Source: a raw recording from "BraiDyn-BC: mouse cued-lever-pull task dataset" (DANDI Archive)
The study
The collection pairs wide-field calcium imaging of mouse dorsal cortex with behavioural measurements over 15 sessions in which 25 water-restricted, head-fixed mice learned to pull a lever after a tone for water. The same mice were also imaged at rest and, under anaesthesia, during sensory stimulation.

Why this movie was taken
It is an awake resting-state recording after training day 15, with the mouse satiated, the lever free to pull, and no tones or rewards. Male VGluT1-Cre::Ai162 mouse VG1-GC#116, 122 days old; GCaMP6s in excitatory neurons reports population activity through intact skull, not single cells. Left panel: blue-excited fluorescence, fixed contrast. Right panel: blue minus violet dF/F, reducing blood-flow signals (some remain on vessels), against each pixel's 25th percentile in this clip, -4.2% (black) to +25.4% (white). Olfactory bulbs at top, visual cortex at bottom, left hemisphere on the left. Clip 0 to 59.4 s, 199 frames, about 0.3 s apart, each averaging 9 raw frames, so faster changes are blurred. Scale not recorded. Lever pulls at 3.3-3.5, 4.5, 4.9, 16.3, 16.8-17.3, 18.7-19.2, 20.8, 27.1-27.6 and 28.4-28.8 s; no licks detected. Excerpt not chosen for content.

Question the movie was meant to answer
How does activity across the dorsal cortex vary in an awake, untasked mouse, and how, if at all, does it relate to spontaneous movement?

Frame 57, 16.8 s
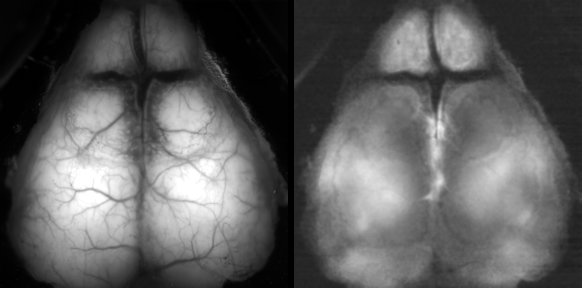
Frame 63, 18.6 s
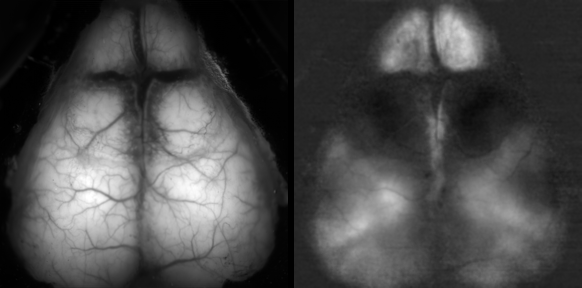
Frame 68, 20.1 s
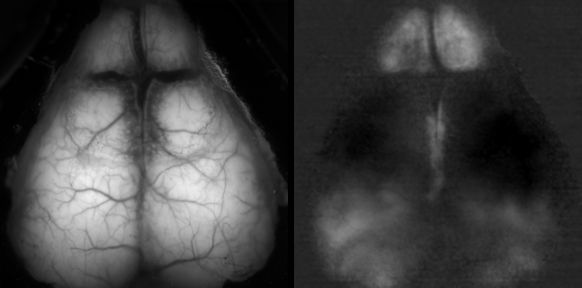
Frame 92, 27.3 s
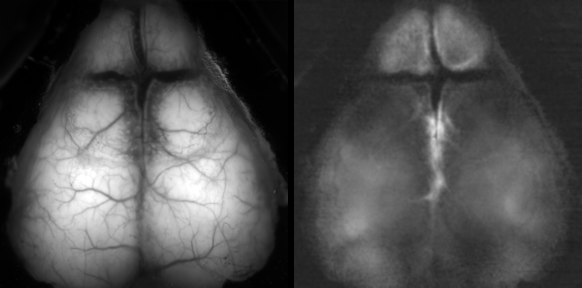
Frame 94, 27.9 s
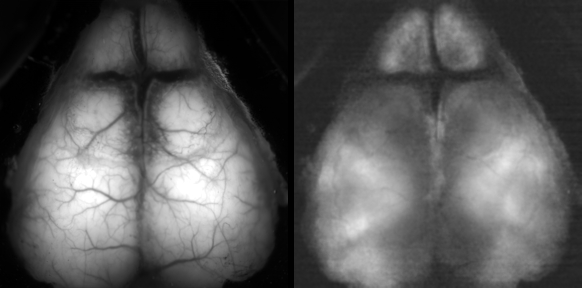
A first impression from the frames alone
Ordered sequence after movement bouts: sensory surge, then oblique parietal-visual bands, then a frontal trough spreading backward. Seen: after the 16.5-17.1 s and 27.3-28.8 s surges, somatosensory activity contracts into mirror-image oblique bands at the front of visual cortex (18.6, 29.7 s). Frontal motor cortex meanwhile goes below reference, and the trough moves into lateral somatosensory cortex (20.1, 30.3 s). A shorter version without a pull runs at 36.3-37.5 s, and a similar order ends the clip. From the notes: the frontal dip is also in uncorrected fluorescence, but half or more of the lateral spread after the big bouts comes from blood correction. Inference: movement may trigger an intrinsic, arousal-linked cortical sequence rather than only evoke sensory feedback. The slow GCaMP6s decay cannot by itself explain why the order is preserved.

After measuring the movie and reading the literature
Frontal cortex usually fades before parietal cortex
In 26 of 29 movement-associated activity surges in three head-fixed mice, activity fell to half at the front of the cortex before it did in a band between touch and visual cortex (median gap 0.4 s), most simply because frontal responses are briefer, whereas a dark frontal dip spreading backward is not a regular feature.

Against the finding first. The frontal trough that spreads backward is not a regular feature: after 17 large bouts the frontal minimum is no deeper than in random windows (p=0.41 corrected, 0.36 blue), and in uncorrected fluorescence it precedes the somatosensory minimum 6 times against 5. The complete three-step order holds in 19 of 28 movement events (16 of 23 blue). Whether anything happens after movement cannot be tested, because load is given in 2-s bins; both bands fall in bins with high load.

What is seen. After the global surges near 17 and 28 s, activity contracts to mirror-image bands between somatosensory and visual cortex while frontal cortex is already at or below reference. In 26 of 29 movement events from five movies and three mice, the band reaches half-decay after frontal cortex (median 0.41 s); in uncorrected blue, 21 of 23 (0.38 s). Moving the regions by 8 px or changing the threshold does not alter this. In one still mouse, 25 events show no lag.

Could processing make it? Violet subtraction supplies about half the band height and most of the apparent trough delay after the first bout, but not the order, which is in blue. Blue still contains blood absorption. Nine-frame averaging gives 0.3-s frames, so lags near 0.3 s are interpolated; the two main-bout lags (0.74-1.83 s) span several frames. The per-pixel 25th-percentile reference is relative to this clip, so 'below reference' does not itself mean suppression. The excerpt is one minute per session.

Reading. I infer that frontal motor cortex responds briefly and sensory/parietal cortex for longer, likely while the body moves. Responses are wider in the band (2.13 vs 1.51 s), and movement events lag more than still ones within movies (p=0.004 corrected, 0.022 blue). Against this: in one task clip still events lag as much as movement events; lag tracks load in both signals in two clips, only when corrected in a third, and hardly in the two task clips; onset lags have zero median but only 16 of 28 fall within a frame. Event p values are optimistic, and the still case is a different mouse. An intrinsic sequence is therefore less likely, not excluded.

Literature. The nearest opened paper, PMC10592480, already reports sustained paw-region activity with minimal net frontal activation during spontaneous locomotion; PMC10120783 reports broad starting activation, then S1 dominance, and increased anterior M2 after spontaneous stopping. What remains is the per-event offset lag, a modest addition.

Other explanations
1. Intrinsic, arousal-linked sequence triggered by movement: about 12%. For: order recurs in three mice; other4 still events lag too. Against: no consistent onset order, no lag in the still mouse, full three-step order in only 19/28. Whole-clip asymmetry against circular shifts is clear only in other4 (p<0.01 both signals); main p=0.07 corrected, 0.03 blue; the other four movies p=0.08 to 0.37. Needed tests not possible here: pupil, movement ends at frame rate.
2. Blood-correction artefact as full explanation: about 8%. It enlarges band height and makes most of the apparent trough delay after the 17 s bout, but the BAND-FR order is in blue (21/23). Blue itself carries blood absorption, so neither is pure calcium. The authors regress violet out with a fitted slope on ROI signals; this movie subtracts it with unit gain.
3. GCaMP6s decay or amplitude difference: about 10% as full explanation, a contributor otherwise. BAND/FR peak ratio is 1.6 and lag correlates with it (0.34 corrected, 0.24 blue). Pure exponential half-decay does not depend on height; deconvolution (tau 0.5-1.5 s) leaves BAND later in both bouts; the still mouse has large events without lag.
4. Active post-movement frontal suppression: not supported (p=0.41, 0.36). The pooled test could miss an effect in a subset of bouts.

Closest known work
Nearest: PMC10592480 (opened, passages). Spontaneous locomotion in wide-field imaging: forepaw/hindpaw cortex strongly active, visual cortex transient at onset, minimal net anterior lateral frontal activation, frontal variance lower during locomotion. Same: posterior-sensory activity with weak frontal response. Left as new: only the per-event half-decay lag and band shape at rest without a wheel.
PMC10120783 (opened, passages): broad activation at starting diminishes at steady walk, S1 nodes largest; decreases in lateral M1 and medial M2 after motorized stopping, but increased anterior M2 after spontaneous stopping, opposite to a regular frontal trough.
PMC5883328 (opened, passages): area-specific temporal filters for running in voltage imaging; S1b and LM have the opposite sign.
PMC13738511 and PMC13746218 (opened, only abstracts available): rotational mode at rest in mouse cortex-wide calcium imaging predicts lever pulls; a lead for rival 1, regions and dataset not stated there.
PMC12307678 (source; opened, passages).

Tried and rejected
Fine-time movement proxy from left-panel flicker: did not track load well enough (r=0.10 skull edge, 0.45 cortex). Whole-clip peak lags: 0-0.3 s, not decisive. Zero-crossing order: depends on peak height and correction. Trough depth and order: not above random windows / 6 vs 5 in blue. 'Onsets are simultaneous' as a per-event claim: rejected, 16/28 within a frame. 'Lag rises with load' as a general rule: rejected for the two task clips. The pooled load correlation in a check included the still mouse; a check replaces it. Slow events are poorly timed by the detector (the 5 s bout gives -0.76 s corrected, +2.44 s blue).

